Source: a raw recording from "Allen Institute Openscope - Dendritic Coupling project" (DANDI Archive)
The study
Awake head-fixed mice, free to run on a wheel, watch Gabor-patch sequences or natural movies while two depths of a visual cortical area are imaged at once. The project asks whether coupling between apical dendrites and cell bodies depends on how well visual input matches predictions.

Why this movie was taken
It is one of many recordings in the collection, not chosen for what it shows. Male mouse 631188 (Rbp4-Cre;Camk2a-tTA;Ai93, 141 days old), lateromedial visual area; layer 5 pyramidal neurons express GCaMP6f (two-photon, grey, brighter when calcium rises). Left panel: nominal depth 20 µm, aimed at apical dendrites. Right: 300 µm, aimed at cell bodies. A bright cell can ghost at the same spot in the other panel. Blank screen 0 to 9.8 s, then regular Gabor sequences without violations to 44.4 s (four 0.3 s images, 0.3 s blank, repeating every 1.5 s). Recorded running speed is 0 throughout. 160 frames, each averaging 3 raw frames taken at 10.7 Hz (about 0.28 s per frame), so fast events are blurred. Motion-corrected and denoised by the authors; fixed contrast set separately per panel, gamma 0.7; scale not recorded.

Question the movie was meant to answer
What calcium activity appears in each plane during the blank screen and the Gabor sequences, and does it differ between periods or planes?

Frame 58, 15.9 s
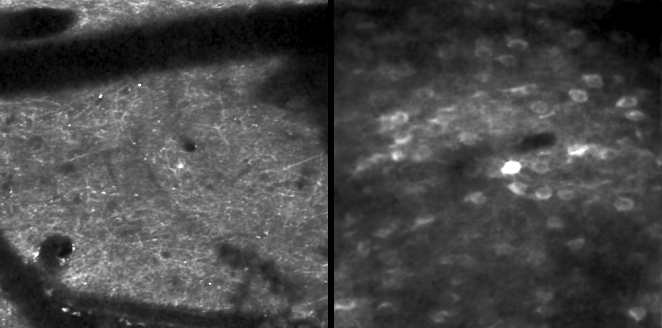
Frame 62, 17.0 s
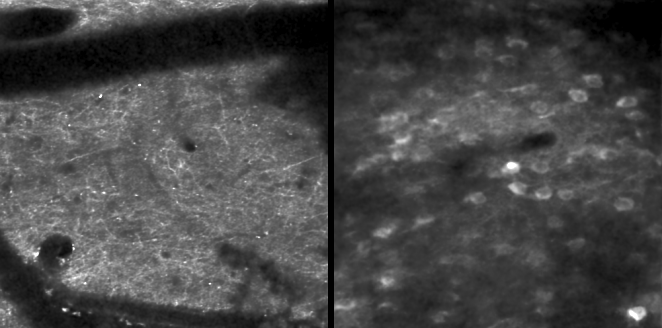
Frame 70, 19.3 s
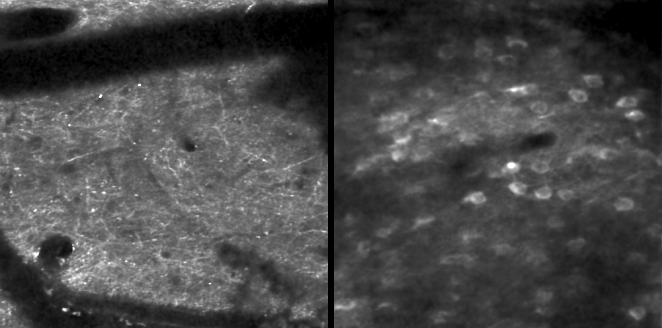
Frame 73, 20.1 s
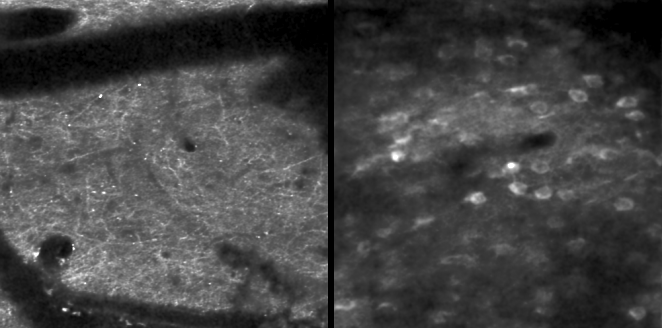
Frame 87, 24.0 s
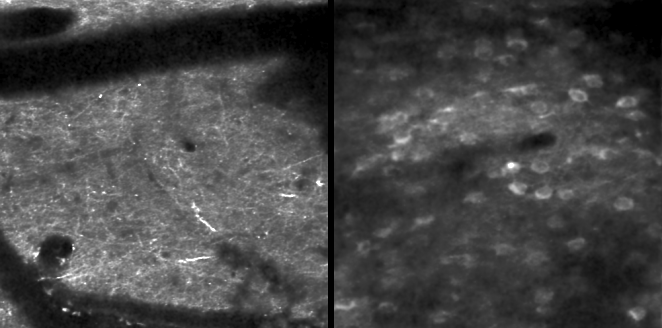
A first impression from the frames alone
All four strong bursts of one layer 5 neuron fall in the last third of the 1.5 s Gabor cycle. Seen: this soma is quiet through the blank and then bursts strongly near 15.9, 27.4, 28.8 and 41.3 s. With sequences starting at 9.8 s and repeating every 1.5 s, the visible onsets (about 15.6, 27.1 to 27.4, 28.8 and 41.0 s) fall roughly 0.8 to 1.3 s into the cycle, near the third or fourth Gabor or the start of the blank. The notes judged each burst alone and called its locking loose. Inference: the cell may be tuned to a late image, to stimulus offset, or to accumulated sequence position, with low reliability (4 of about 23 cycles). A weak brightening at 31.3 s, about 0.5 s into its cycle, does not fit, and four events could cluster by chance.

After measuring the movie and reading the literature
Neuron's bursts show no demonstrable sequence timing
One deep cortical neuron does fire four strong bursts while a mouse watches repeating image sequences, but only two of the four begin in the last third of the repeat, and their timing cannot be told from random, so they do not show that the cell marks a late image or a position in the sequence.

The decisive test, a whole-session phase histogram with stimulus identities, cannot be run on this 44 s excerpt. The tests that can be run went against the claim.

A layer 5 neuron in the lateromedial area bursts strongly four times during repeated Gabor sequences. The bursts are real: 25 to 34 noise units above baseline at 15.9, 27.4, 29.0 and 41.3 s, with a fifth event of 8 units at 31.3 s and nothing above 0.6 in the blank. The soma does not move.

The proposed timing does not hold. Kernel-fitted onsets of the four fall at 0.05, 0.9, 1.0 and 1.37 s of the 1.5 s cycle; the fifth at 0.35 s. Two of four are in the last third, whichever way frame labels are shifted within half a frame. Four random times cluster this tightly in 35 to 47% of draws, and five in 75 to 84%; an amplitude-weighted test gives p=0.44. Silence in the blank has chance probability 29 to 37%.

This is not proof of randomness. Four events would reveal locking of SD 0.1 s 94% of the time, but SD 0.3 s only 16%. Some results lean the other way: about 83% of inferred activity falls in the 0.9 s from phase 0.9 through the wrap to 0.3, and the deep plane as a whole has 1.5 s power.

The phase tests can find a preference elsewhere. Population events pass in 2 of 3 other Gabor movies (p=0.001, 0.018; the third 0.31), and 3 of 6 cells with at least four events have uncorrected p<0.05; this cell does not. The main-movie population is borderline (p=0.065), with most events at 0.3 to 0.6 s, not late.

Averaging three raw frames, denoising and saturated display blur onset times by up to about a frame, enough to let eyeballed phases look tighter than they are; they would not create the bursts. The short excerpt is the main limit, since it supplies only four events to choose from.

Seen: bursts and their scattered phases, in one cell. Untested: cause. Image tuning, orientation gating (the sister protocol redraws orientation each sequence), offset, sequence position and brain state cannot be separated.

Side observation: layer 1 segments picked by correlation brighten with three of five events, barely at 27 s and not at 15.9 s; parentage is inferred.

The record reports no such result and I found no paper on this dandiset. The nearest paper opened, PMC10849505, already describes element-selective and grey-period cells in V1 layer 2/3. Nothing new is demonstrated.

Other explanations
1. Ordinary but unreliable tuning to a late Gabor image (about 15%). For: some other cells pass a per-cell phase test: 3 of the 6 cells with at least 4 events over four Gabor movies have p<0.05 uncorrected (main 576,242 p=0.009 at 0.15-0.44 s; V1 595,231 p=0.016; LM 334,303, another mouse, p=0.004 near 1.0 s). Two of these lie in other recordings and event detection was automatic, not checked by eye. Against: this cell p=0.68 by those automatic events (p=0.47 fitted), silent in about 18 of 23 cycles.
2. Orientation gating, included in that 15%: in the sister protocol the mean orientation is one of four, redrawn each sequence (PMC10192216), so a tuned cell might answer about 1 cycle in 4. Against: this block is called 'fixed', which may mean constant orientation (inference), and the phase still scatters. Untested, because stimulus images are not supplied.
3. Offset, blank or accumulated sequence position (about 5%). For: onsets at 1.37 and 0.05 s. Against: onsets at 0.9, 1.0 and 0.35 s. Position cannot be separated from image without reordered sequences.
4. Shared brain state (about 5%). For: several other ROIs are active with the 15.9 and 41.0 s bursts. Untested: no pupil or face data; running was 0.
5. Artefact of imaging or processing creating the bursts (under 1%): z 25-34 against ring changes of only a few z, stationary soma.

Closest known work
Nearest, opened: PMC10849505 (passages read), L2/3 V1 cells selective for each element of a learned ABCD sequence, plus grey-responsive cells and temporally specific activity in the intersequence grey. Same: sequence-phase selectivity in mouse visual cortex. Differs: layer, area, gratings, 500 sequence presentations. What is left as new: nothing demonstrated; an L5 LM example would be a new case of this kind. PMC10192216 (passages read): same 1.5 s Gabor design, sequence-aligned traces per caption; different dataset. PMC10860604 (passages read): mean sequence responses and violation selectivity in V1 L2/3 and L5 somata and dendrites; no claim of this kind in the passages read. PMC6974354 (abstract only, not opened): L5 soma-tuft coupling with fewer transients in tuft than soma; relevant only to the L1 side note. PMC7018721 (abstract only, not opened): sparse, variable V1 responses to natural images.

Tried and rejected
Label-time convention: shifts of -0.14 to +0.14 s leave 2 of 4 in the last third. Kernel rise times of 0.03-0.15 s gave the same onsets within 0.06 s. Population support: main-movie events per 0.3 s bin are 7, 19, 13, 15, 10, most at 0.3-0.6 s, so they do not support a late code; naive Rayleigh p=0.04 became 0.065 when events within a cycle were moved together. Power at 1.5 s was strong in two other movies (ranks 2 and 1 of 105) but weak in other2 (rank 44), which passed the event test, while other3 (rank 1) failed it: the two population measures disagree. Parent of the L1 segments: L1 pixels chosen by correlation with the soma (circular) rise to z 11.2, 5.5 and 11.0 at 28.8, 31.3 and 41.0 s, but 2.6 at most at 26.8-27.4 s and 0.3 at most at 15.6-16.5 s (seen). Parentage unproven. Same-mouse LM movie as a repeat: field looks different.

